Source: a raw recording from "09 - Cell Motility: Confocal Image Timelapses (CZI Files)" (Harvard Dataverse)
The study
Live cells carrying a constitutive red reporter were imaged hourly in hydrogels (3D culture inferred) under three conditions, Control, Stiff and CondMed, with three gels per condition and three fields per gel, in four sessions. Species, cell type and gel composition are not stated.

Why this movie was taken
It is one recording of many, collected for cell tracking, and was not chosen for what it shows. Condition CondMed (inferred: conditioned medium), gel 2, field 1. Confocal, 10x/0.30; one 639 µm field shown twice, 1.07 µm/pixel. Left, grey: red reporter, maximum projection of 27 planes (nominal step 5.67 µm). Right: the same signal in red over brightfield (middle plane only), used by the authors to track gel drift. 10 frames, 1 h apart, labelled hours 15-24; hour 0 and treatment timing and dose are unknown. Gamma 0.65, brightest parts saturated, contrast fixed within the movie. Drift in xy and focus is uncorrected: motion shared by the whole field is gel or stage drift, and cells can change brightness by entering or leaving the imaged depth. Brightfield also shows objects outside that depth. Large round outlines are unidentified.

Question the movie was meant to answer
Do reporter-carrying cells move or change shape over these hours, beyond any motion shared by the whole field?

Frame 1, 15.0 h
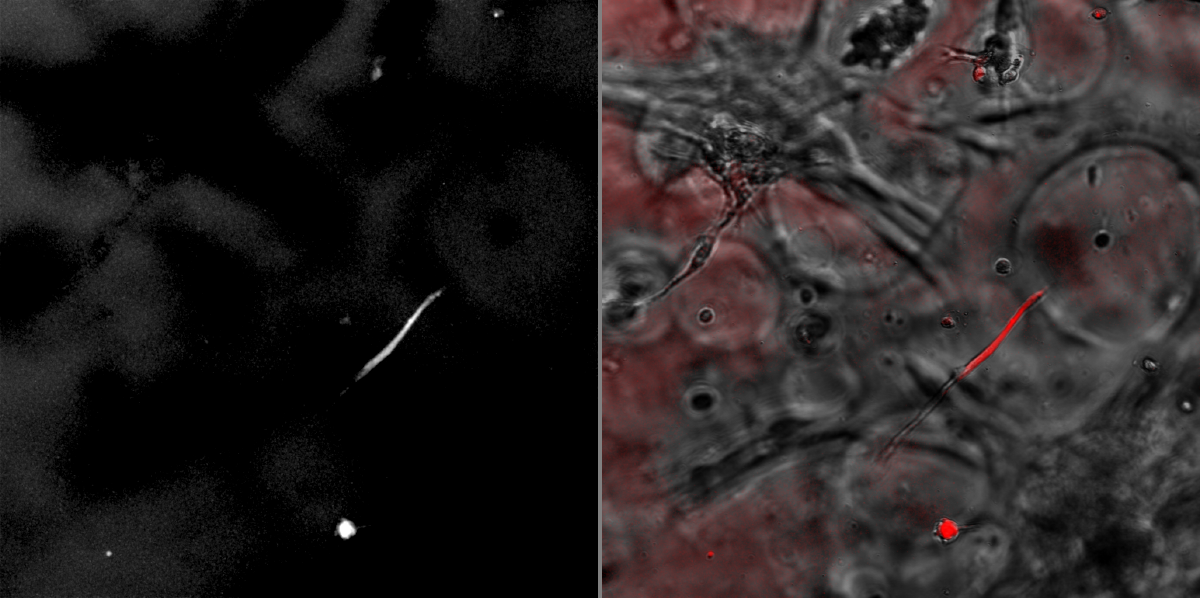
Single cells carrying a constitutive red reporter sit in what is probably a 3D hydrogel, where moving means extending a protrusion, gripping or squeezing through the matrix, and contracting the rear with actomyosin. Conditioned medium would bring in factors secreted by other cells, which could alter that cycle. Because the reporter is always on, it marks cell body and shape rather than signalling, so the test is whether cells move or reshape independently of the gel.

At 15 h the cells are in contrasting states. One is strongly polarised: its reporter-filled body is a spindle about 130 µm long, and in brightfield a thin, double-edged strand continues roughly 100 µm from its lower end. Faint specks of reporter already lie in the strand 10-25 µm beyond the body, so it is probably the cell's own thin process, though a neighbour or a track in the gel is not excluded. Below it, a compact bright cell about 20-25 µm across is rounded, with reporter running faintly into a thread on one side; it may be poorly attached, preparing to divide or dying, and one frame cannot say which. Small reporter-bearing bodies lie near the top edge.

A granular, branched structure with little reporter, and several broad, blurred dark processes, may be unlabelled cells, some outside the focal plane. The diffuse haze is probably background. Direction of travel is still unknown.

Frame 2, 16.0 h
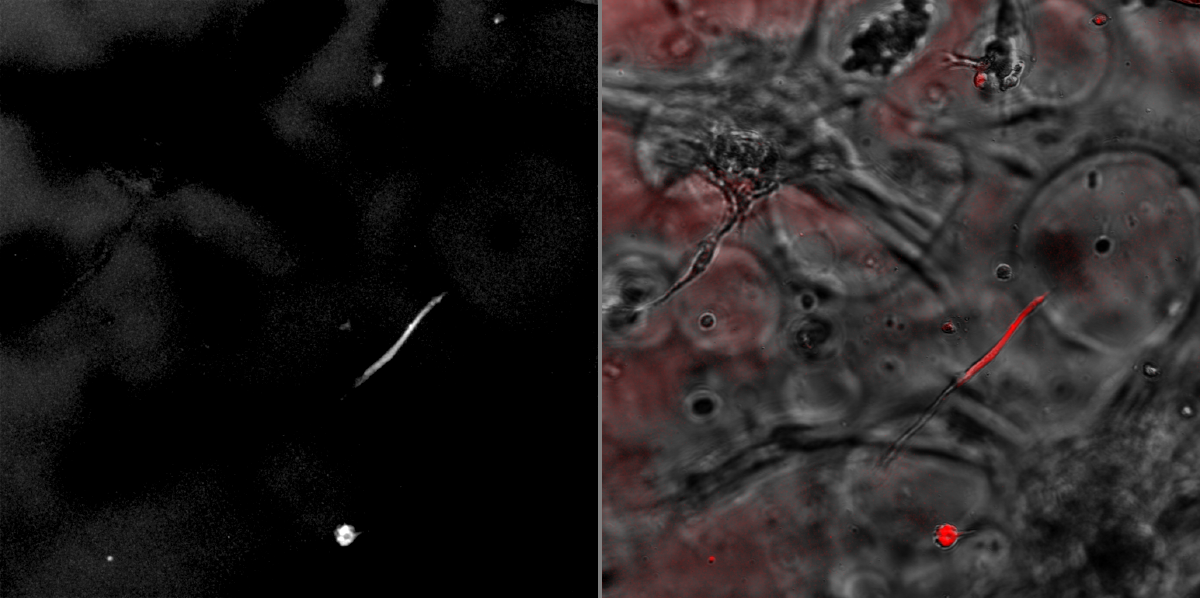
Over this hour the elongated cell holds its position and its polarised shape. The whole field slips about 6 µm in one direction, and both ends of the spindle slip with it, leaving no migration relative to the gel. Its length is essentially unchanged, so any protrusion and rear contraction balance out or are too small to see at hourly sampling. A stable spindle like this is probably held under tension between adhesions at its ends. The strand stays joined to the lower tip, and the faint specks of reporter inside it persist but are weaker, so cytoplasm is not yet filling it.

The compact cell stays rounded and keeps its thread, which still carries a short tapered nub of reporter. Inside the cell a small pocket now lacks reporter while bright cytoplasm surrounds it. A vacuole or a cluster of granules that excludes the reporter would look like this, and so might a fold in the cell. It has neither split nor spread, so division remains unproven.

The small reporter-bearing bodies near the top edge also keep their places in the gel.

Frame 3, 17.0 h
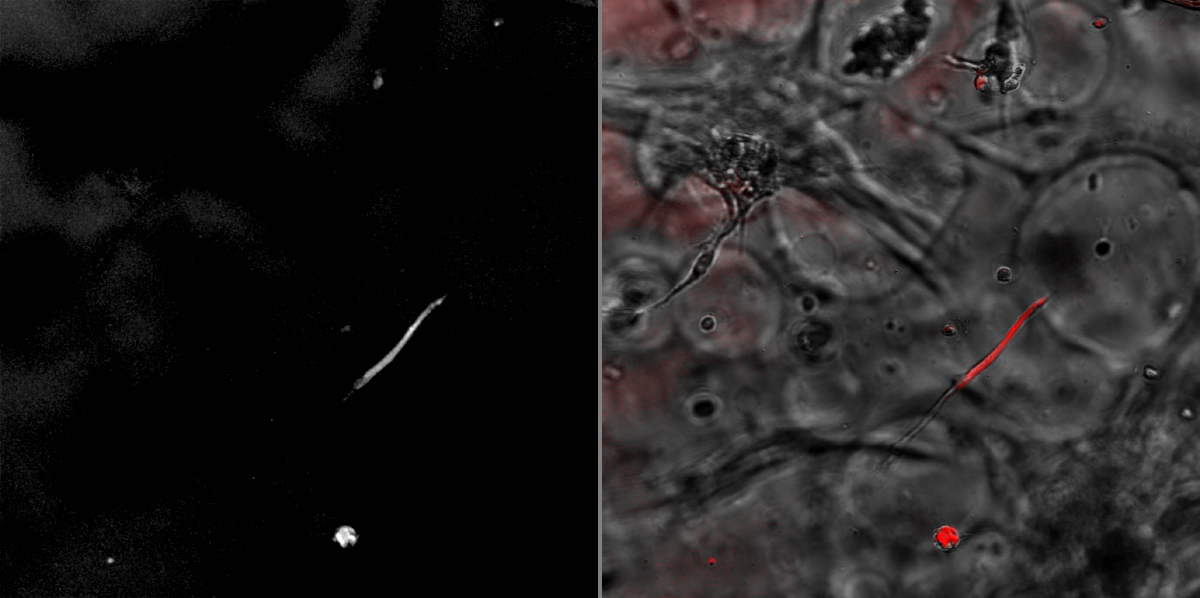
The elongated cell stays anchored but begins to redistribute its cytoplasm. Its body follows the field's further slip of about 3 µm and both ends hold in the gel, yet the centre of its reporter moves about 6 µm toward the lower end, undoing a smaller upward shift of the previous hour. The lower taper gains reporter relative to the rest of the body, and the faint, broken trail in the strand is again about as clear as at 15 h. Cytoplasm is probably being pushed along a fixed process, as when a cell prepares to advance along an extension, but one hour of change this small could still reverse.

The compact cell keeps a near-round outline in brightfield, and the reporter-free pocket inside it now opens to one side of the reporter-filled region. Because the outer edge does not fold inward with it, a vacuole or granular zone displacing cytoplasm fits better than a notch in the surface. Its thread is thinner but still attached, with a small nub of reporter at its base. It has not divided or spread.

Reporter objects and haze all dim together, so this is no loss of cells or of reporter in any one cell.

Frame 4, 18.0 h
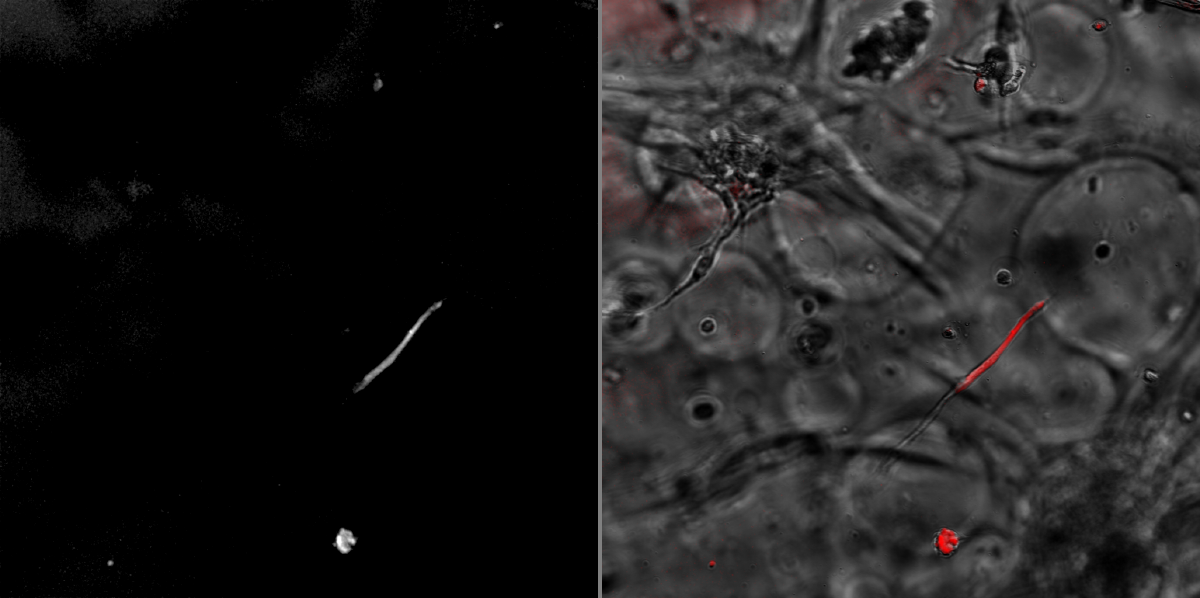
The elongated cell holds still this hour while its surroundings move. The shared slip is about 3 µm; in brightfield both ends of the spindle keep their places in the gel, and the upper reporter tip changes by no more than about 2 µm. Its reporter centre shifts by only about 1 µm, so neither end is being drawn in. The faint trail in the strand falls to a few specks, but every reporter object dims in step, which can hide so weak a signal; the strand itself is unchanged.

Beyond the upper tip, a broad, blurred dark band bends into a hook relative to the gel. It is out of focus and carries no visible reporter. Sharp objects nearby look the same as before, so a focus shift does not explain the change; it is probably a process of an unlabelled cell, though its identity is unknown.

In the compact cell the reporter-free gap opens wider, giving the reporter an irregular, notched shape inside a cell outline that stays near-round. Cytoplasm is probably being displaced within the cell, by a vacuole or granules, more than the cell edge is blebbing. It remains bright and has not divided, spread or broken up.

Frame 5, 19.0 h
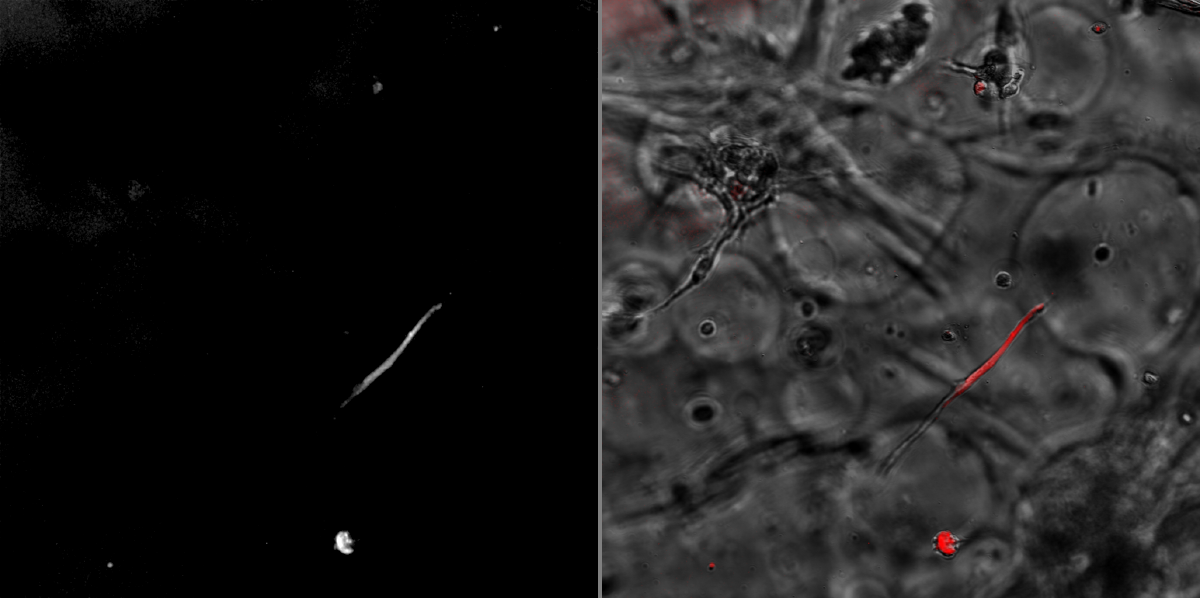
The elongated cell pushes cytoplasm into its lower process. Reporter now forms a continuous taper reaching about 20-25 µm down the strand from the body's end, relative to a gel that slips about 3 µm, and the reporter centre moves another 3-4 µm the same way. The signal in this stretch rises from almost nothing to about a tenth of the body's, although all other reporter objects dim slightly, so general brightening is not the cause. The strand keeps its place, so this is filling of an existing process rather than outgrowth, and the case that the strand belongs to the cell is stronger. The upper end stays put: the cell reshapes without moving as a whole. Cortical contraction could be driving the flow, but nothing here reports force.

Behind the strand, a long, blurred process without visible reporter loses roughly 100 µm of its length and ends in a dark, rounded knob. So fast a shortening would suit a process that lost its grip and recoiled, though part of it could have tilted out of view.

The compact cell's reporter is now a crescent, but its brightfield outline stays near-round, with a granular, reporter-free zone filling the gap. A vacuole or granules displacing cytoplasm would fit; so could early death. It has neither divided nor spread.

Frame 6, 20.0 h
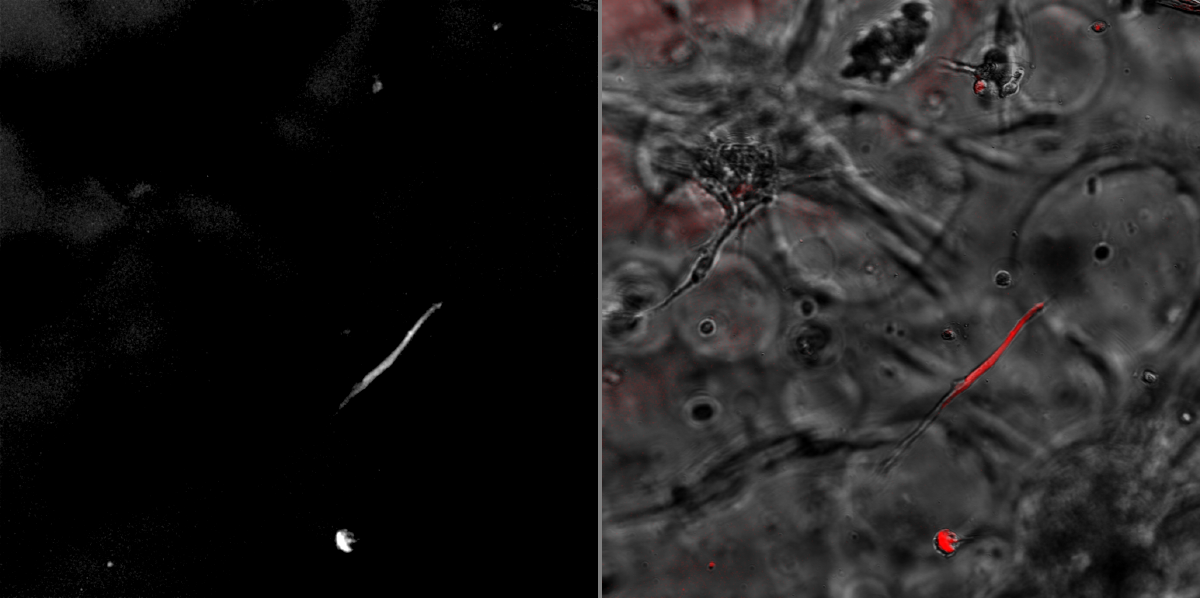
The elongated cell keeps moving cytoplasm toward its lower end. Its reporter centre shifts a further 3-4 µm, the lower half of the body is now as bright as the upper half or brighter, and the signal in the strand rises again relative to the body. Both ends of the spindle stay fixed in the gel, which slips back about 1 µm against its earlier direction. Filling that continues for a second hour is no flicker and fits flow inside a cell held at both ends.

The blurred dark process that had shortened behind the strand thins at its knob and reaches forward again by some 35 µm, as a living process would when it re-extends. The hooked band beyond the spindle's upper tip also changes shape strongly. Small sharp objects in the gel stay unchanged, so these are real movements of structures that show no reporter.

The compact cell stays stationary, and its reporter remains a crescent inside a near-round outline, with the thread clear in brightfield. The lasting gap points to a persistent reporter-free compartment, but does not establish death.

The branched structure's granular body changes its outline and internal texture, which a living cell remodelling explains better than altered focus.

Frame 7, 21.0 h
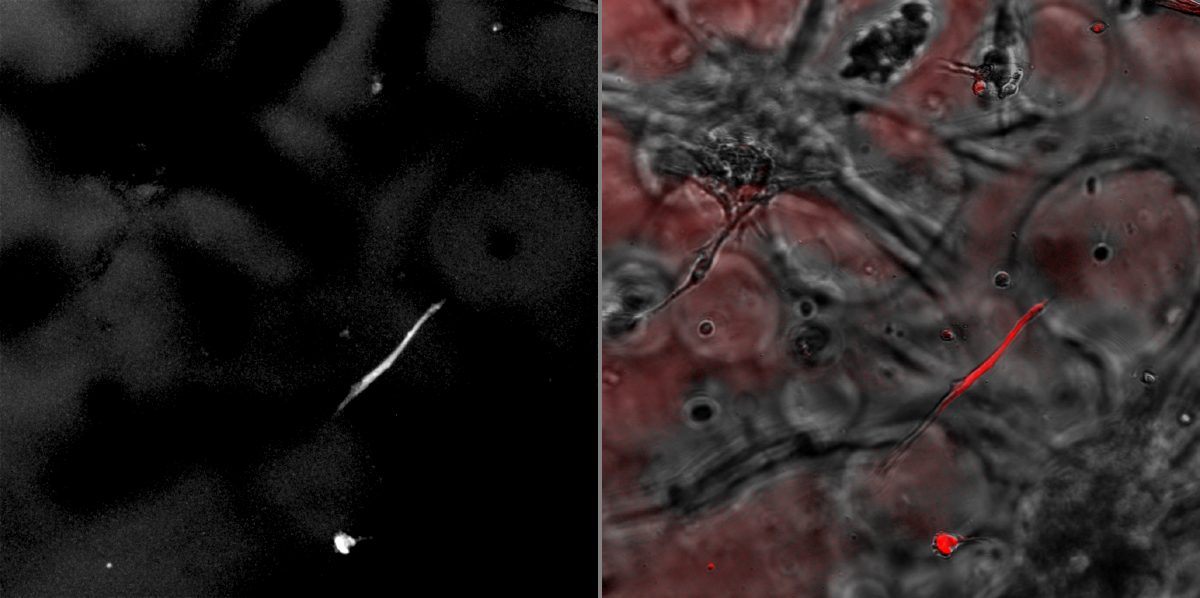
The elongated cell continues to load its lower end. Reporter in the strand reaches about a fifth of the body's level and the taper where body meets strand about half, while the reporter centre moves another 1-2 µm downward. Every reporter object brightens this hour, but the lower end gains relative to the body, so the redistribution is real; the slightly longer faint tips may only have become visible. Both ends of the spindle stay fixed in a gel that slips about 1-2 µm.

In the compact cell, cytoplasm refills part of the reporter-free gap, turning the crescent into a lobed wedge, and reporter again shows along the side thread, about as far as it did at 15 h. The thread is therefore a process of this cell. A gap that partly closes suggests a changeable compartment in a living cell more than steady collapse, though early death is not excluded. The cell has not moved in the gel.

The haze now fills several large round outlines and leaves the branched structure's process dark. It probably comes from gel material or trapped fluid, with reporter-free cells excluding or shading it. The granular body narrows again and its texture shifts, while sharp objects nearby do not change, so it is remodelling.

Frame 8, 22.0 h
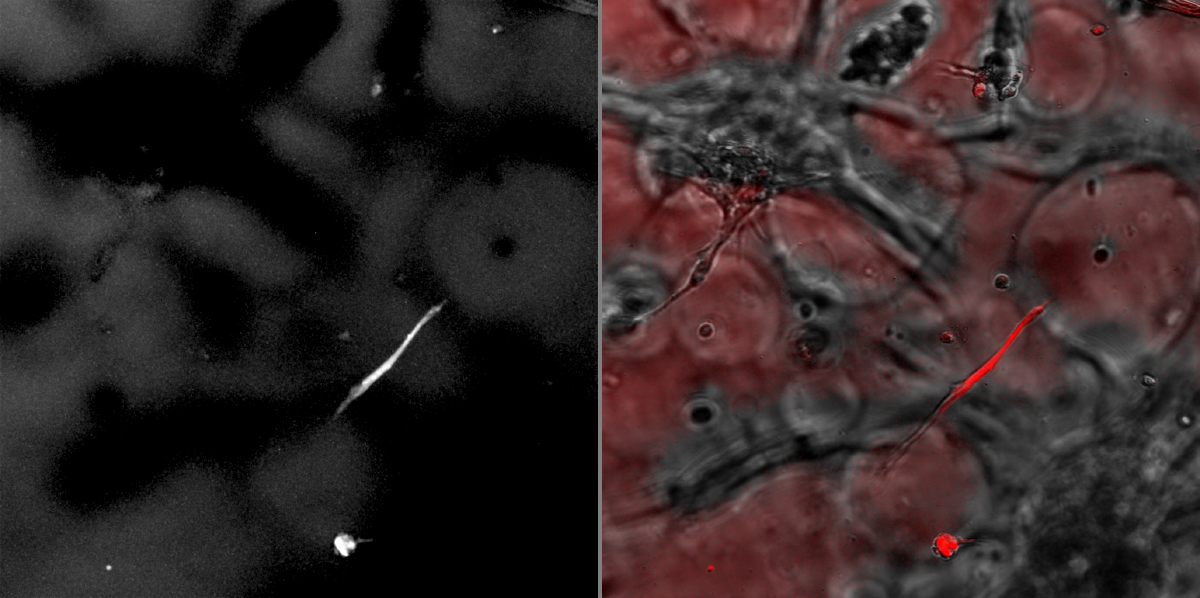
The elongated cell's downward shift of cytoplasm is levelling off. Its reporter centre moves only about 1 µm more and the strand's share of reporter rises slightly, leaving the lower half of the body clearly brighter than the upper. The bends and both brightfield ends follow the shared slip of about 2-3 µm, so the body does not advance; steady tension between adhesions at its two ends is the likely reason. Reporter shows a few micrometres farther out at both tips, but every reporter object and the haze brighten again, so faint cytoplasm becoming visible explains this better than growth at both ends.

The compact cell's reporter becomes rounder as more of the gap fills, and its side process carries reporter more distinctly, without reaching farther than before. A cell that refills its interior while keeping a process is more likely alive than breaking down, though early death is still possible. It has neither divided nor moved beyond the gel.

The brighter haze outlines the branched structure's broad processes as dark gaps, which supports reporter-free material, probably cells, excluding or shading it.

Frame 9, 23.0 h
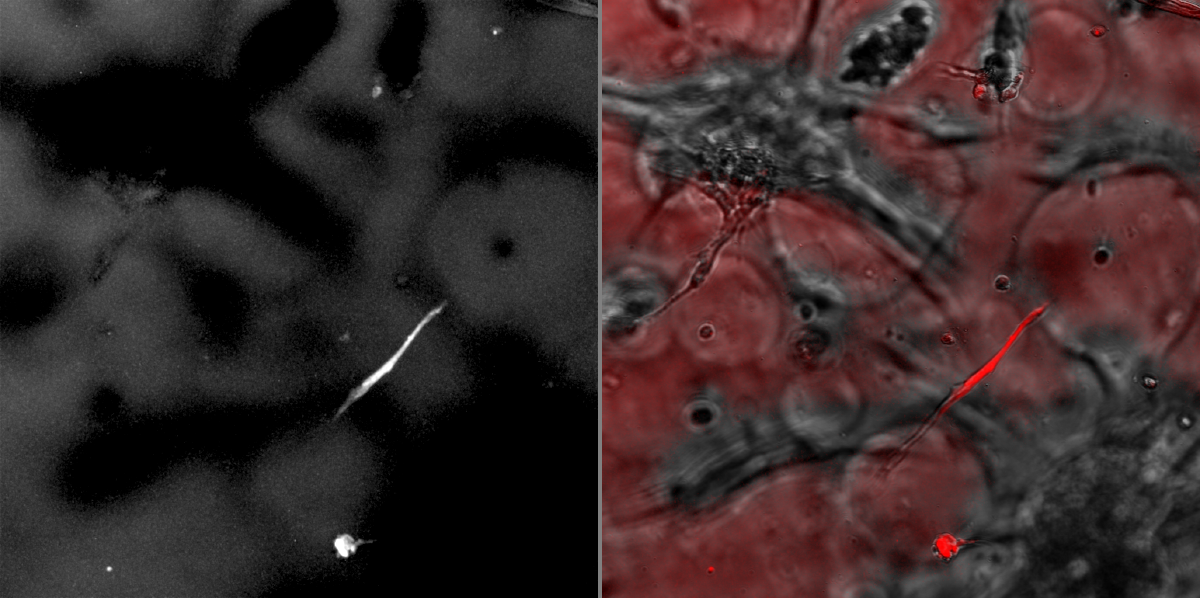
The elongated cell stays anchored at both ends, and its internal shift has stopped. The gel slips about 1.5 µm this hour, and the spindle's bends and ends go with it to within 1-2 µm, too little to count as movement. The balance of reporter between upper body, lower body and strand is unchanged from the previous hour, so the cytoplasm that moved down is being held there. The cell is probably keeping steady tension between its adhesions rather than migrating.

The compact cell also stays put and remains rounded. The reporter-free gap is narrower, reduced to a cleft on one side, and reporter in its side process is traceable perhaps 3-5 µm farther out. That could be slight extension, but a faint tip becoming visible as all reporter objects brighten is as likely. It has not divided, spread or broken up.

The branched structure's granular body rearranges its internal texture, and its reporter patch is broader and brighter. Brightening explains part of the patch, but sharp objects in the gel look the same as an hour earlier, so the change in texture is probably cell remodelling rather than focus.

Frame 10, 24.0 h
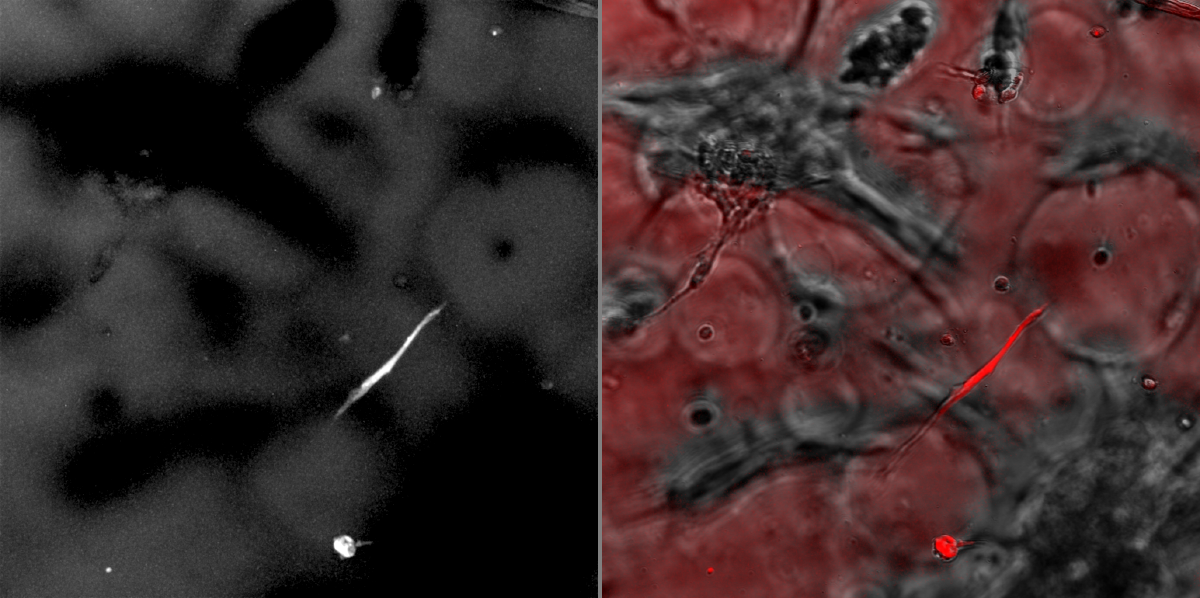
The elongated cell ends the recording still anchored. Its bends and nearby particles shift together by only about 1 µm, and both ends stay within about 3 µm of that. Reporter remains in the lower process. Over these nine hours the centre of its reporter moved about 11 µm toward the lower end, mostly between 18 and 21 h, inside a spindle whose ends did not migrate. Contraction pushing cytoplasm between end adhesions is a likely cause, although neither force nor adhesion is imaged.

The compact cell also stays in place and keeps its reporter-filled side process. Cytoplasm has refilled most of the gap, leaving a round reporter region with small dim pockets inside, and the possible extension at 23 h has not continued. Nine hours without splitting makes my early idea of rounding for division unlikely, leaving a poorly spread cell with a changeable reporter-free compartment, or a slowly dying one.

The hooked band beyond the spindle's upper tip has largely gone, leaving a nearly straight edge, and the granular body has rearranged again, while sharp objects stay unchanged. The most mobile structures here are therefore ones without visible reporter. Two tracked cells in one condition cannot show what conditioned medium does.

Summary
In a 3D gel, a cell usually advances by extending a process, gripping the matrix and contracting its rear. Here the elongated cell reshapes inside without completing that cycle. From 15 to 24 h its spindle and the thin strand below it follow the shared field drift, about 19 µm in total. Faint specks of reporter lie in the strand from the start. From 19 h a continuous taper of reporter fills its upper part, strengthens until about 22 h and stays. The centre of the cell's reporter moves about 11 µm toward that end, mostly between 18 and 21 h, while both brightfield ends keep their places. Cytoplasm has therefore moved along an existing process, in a cell probably held by adhesions at both ends.

The compact cell keeps a near-round outline and its side process, but its interior changes: a reporter-free pocket appears at 16 h, opens until the reporter is a crescent at 19-20 h, and mostly refills by 24 h. A vacuole or granules displacing cytoplasm would explain this; slow death remains possible. Neither cell divides.

Structures without visible reporter move most. A blurred process behind the strand shortens by roughly 100 µm between 18 and 19 h and partly re-extends by 20 h; a band beyond the spindle's upper tip hooks and later straightens; and the granular, branched body keeps rearranging.

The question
The movie answers partly. Cells change shape or internal layout, but neither tracked cell migrates beyond the shared motion: the elongated cell, the compact cell and the reference particles shift by similar amounts. The best evidence of change is the elongated cell's lower process, whose reporter rises from about 3% of the body's level at 15 h to 10% at 19 h, when every object is dimmest, and to 20-25% at 21-24 h. Focus drift is an unlikely cause, because sharp objects in the gel stay nearly identical. The structures without visible reporter do move or reshape, so tracking only reporter-bearing cells misses much of the motility here. In a control gel of the same session, another spindle with a reporter-poor process also redistributes reporter without leaving its place, so this behaviour is not special to conditioned medium. A treatment effect would need many cells per condition.

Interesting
1. The elongated cell's strand carries little reporter until cytoplasm fills it. It may be a thin anchored process that precedes body movement, or a track the cell follows. I am confident that reporter enters it, less so that the whole strand is cell. A membrane dye, actin label and faster imaging would test this; laser-cutting the strand would test tension.

2. The compact cell gains and largely loses a reporter-free compartment while its outer edge stays near-round. This suggests displaced cytoplasm rather than surface blebbing; confidence is moderate for the location, low for the identity. A fluid-phase dye, a lipid dye, a nuclear stain and a viability dye would separate vacuole, droplet, nucleus and early death.

3. The process behind the strand shortens within an hour and then reaches out again. Loss of grip followed by renewed extension is my guess, with low confidence because it is out of focus. A label in all cells, with brightfield at several depths, would test it.

4. The haze fades by 19 h and returns at 21-24 h, but cells and inert-looking particles dim and brighten with it, and the other fields checked from the same session, including two control gels, do much the same. Illumination, detection or the optical path is therefore the likely cause, not reporter expression or conditioned medium. Dark forms in the haze still probably mark reporter-free cells excluding or shading it. A reporter-free gel and a brightness standard would help.

